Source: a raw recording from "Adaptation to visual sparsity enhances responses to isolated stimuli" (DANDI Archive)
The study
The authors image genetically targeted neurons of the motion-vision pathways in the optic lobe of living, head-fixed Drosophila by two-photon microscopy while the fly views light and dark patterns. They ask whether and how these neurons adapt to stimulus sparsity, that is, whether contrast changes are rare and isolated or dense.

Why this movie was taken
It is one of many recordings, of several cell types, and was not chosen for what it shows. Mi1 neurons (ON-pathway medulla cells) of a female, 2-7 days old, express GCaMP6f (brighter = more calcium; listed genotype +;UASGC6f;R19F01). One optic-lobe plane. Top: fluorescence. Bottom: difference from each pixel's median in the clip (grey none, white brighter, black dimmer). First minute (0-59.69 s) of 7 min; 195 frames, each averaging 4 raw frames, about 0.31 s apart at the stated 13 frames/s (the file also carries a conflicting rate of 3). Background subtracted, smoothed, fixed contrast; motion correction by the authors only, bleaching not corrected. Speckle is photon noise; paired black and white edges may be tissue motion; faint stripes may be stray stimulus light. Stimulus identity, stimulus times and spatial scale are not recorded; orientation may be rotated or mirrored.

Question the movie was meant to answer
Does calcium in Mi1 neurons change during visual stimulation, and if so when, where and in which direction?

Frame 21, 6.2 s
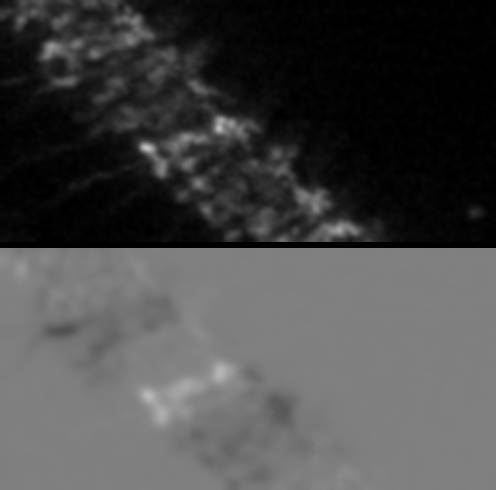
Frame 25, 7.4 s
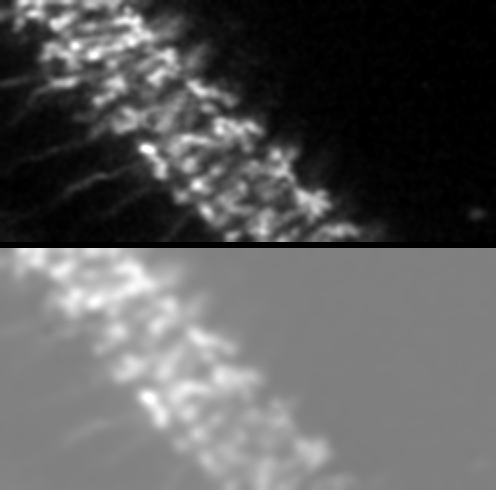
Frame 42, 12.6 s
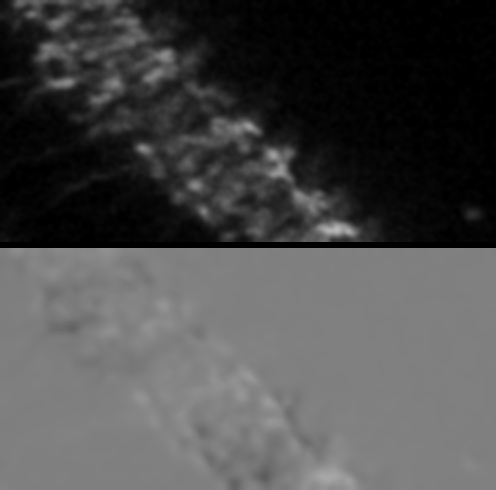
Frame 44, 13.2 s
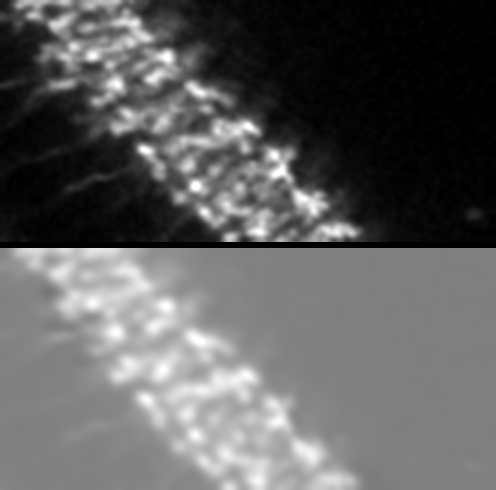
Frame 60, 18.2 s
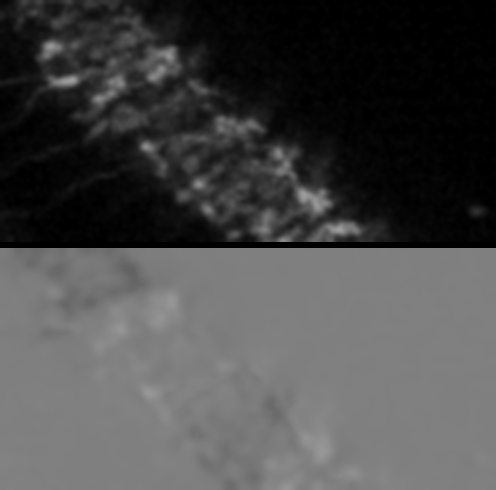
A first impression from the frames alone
Far-end columns switch up and down as one block, with a sharp border that returns to the same place all minute. The far-end arbors are raised together on both flanks at 1.5-4.9 s, dark together at 30.5, 35.7 and 40.9 s, very bright at 43.7-44.0 s and modestly raised at 57.8-59.7 s. Each time they end at nearly the same straight line running along the column axis. The adjacent strip can do the opposite, being raised at 18.2 and 30.5 s while the far end is dark. At 39.1 s the raised zone ends one strip further on, as if the borders come in steps. A single smoothly moving edge does not predict borders that return to fixed tissue positions. A stimulus drawn on a fixed grid of bars or patches would, and its projection would have to stay stable on the retina. A functional grouping of neighbouring columns, or a screen edge, is the less likely but more novel reading. The border also gives an internal ruler for gaze: retinal movement larger than about a column should shift it.

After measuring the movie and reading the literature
Sharp switching borders are probably column edges
In a fly's visual brain, strips of Mi1 neuron signal brighten and dim with borders that stayed put for the one minute seen, probably because each strip is one repeating column, although it was not shown that a strip is a single cell.

What cannot be settled comes first: the stimulus, its times and the spatial scale are not recorded, so neither a stimulus grid nor single-cell identity could be tested directly, and matching fibres to tiles mostly failed (1 of 6 significant as expected, 1 of 6 significantly wrong).

Mi1 neurons report brightening, and EM shows each keeps to one medulla column (PMC5435463). The reader saw the far end of the Mi1 band switch with a sharp border that keeps its place.

The border is real in this fly. It sits at s=46-48 in both halves of the minute and in surges alone, in 5 of 5 depth segments and in 9 of 11 between-surge epochs. Its sign reverses: about -0.85 at 1.5 s, +0.53 at 30.5 s, -0.66 at 43.7 s, against noise of 0.09.

It is one of about six, at 25, 47, 71, 92, 115 and 139. Three are strong; 25, 71 and 139 are less consistent, with steps in 6, 5 and 2 of 11 epochs against 2 to 6 of 11 at mid-tile controls. The 'block' is two tiles that usually move together but part at 1.5, 3.4 and 57.8 s. The neighbouring strip does not rise absolutely at 30.5 s; it stays near its mean while the far end falls.

I favour column edges (about 0.65). In mid-band the anatomy repeats every 22 px, also in the 30 dimmest frames (p=0.011), and borders fall on darker gaps. The whole-band profile does not show this significantly, and the fibre flank has other periods. Half-tiles share activity (r=0.75-0.89); across borders r is near zero at three of six and 0.34-0.64 at three. Some fibre gaps are about half a tile, so two columns per tile remains possible. If tiles are columns, any small pattern gives stepped borders without a grid aligned to tissue, and the border is no ruler for gaze.

Could processing make it? Summing along an axis chosen for high correlation favours stripes, and subtracting the global signal can create opposite signs. But borders recur in segments without full summing, and the steps appear in simple differences. Averaging four raw frames blurs time, not space; 1 px smoothing can only soften a border. The one-minute excerpt limits how long 'fixed' can be claimed.

Repeats: weak in 1 of 3 other movies. The source paper was not readable. Mi1 has been imaged cell by cell (PMC13211874); only this border map would be new, with an ordinary probable cause.

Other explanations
1. Fixed stimulus grid sets the border positions: about 0.17. For: reversals, steps, far-end pair r=0.55 above a shift null. Against: borders lie on darker anatomical gaps in mid-band, which a grid would not have to do. Neighbour correlations otherwise -0.17, -0.07, 0.21, -0.16, 0.26 are within the null except the last (p=0.03 uncorrected). A stimulus may drive the tiles under any explanation.
2. Two or more columns per tile, grouped by stimulus or circuit: about 0.14. For: fibre gaps of 8-14 px as well as 20-24 px, weak extra dips at 81 and 101. Against: mid-band anatomical period equals tile period.
3. Screen edge: about 0.02. Against: reversing sign, several borders.
4. Motion, bleaching or processing: about 0.02. Shift SD 0.3-0.7 px, maximum 2.2; 47 found in 5 of 5 unprojected segments.
Gaze ruler: not supported. If borders are column edges, eye movement changes which columns are lit, not where edges lie.

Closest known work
Nearest: PMC5435463 (opened, passages): EM shows Mi1 is unicolumnar. Same: the unit proposed here. Differs: anatomy only.
PMC13211874 (opened, passages): two-photon GCaMP6f in Mi1, receptive fields cell by cell with 5-degree noise bars. Same: cell and sensor. Differs: the passages read contain no border map along the band.
What is left as new: only a one-minute map of fixed activity borders along one Mi1 band.
PMC8371135 (opened, passages): Tm cells with 5-degree bars, Tm9 OFF field about 6.9 deg. Different cells.
PMC10103069 (opened, passages): retinal movements shift receptive fields; bears on the gaze idea only.
PMC7515906 (opened): passages found held nothing relevant.

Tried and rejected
A unique border: rejected, though 47 is among the three clearest. One far-end block: rejected. Motion as cause: rejected. Fibre-to-tile matching: 3 of 6 best matches as expected, 1 of 6 significant, 1 significantly wrong. Regularity of the six borders: p=0.0015 against random borders at least 8 px apart, but I chose the six and left out weaker dips at 81 and 101, and a windowed measure gave less even spacing (21, 24, 17, 27, 23). Per-epoch edge lists contain many small edges between borders. Axis-free clustering gave oblong tiles but also a flank cluster and splits in the lower band. Phase-correlation registration of rec_16123679 gave shifts of up to 17 px and was replaced by a bounded search. A wrong-axis projection of rec_16123726 was discarded. Neighbour correlation as a grid test: inconclusive.

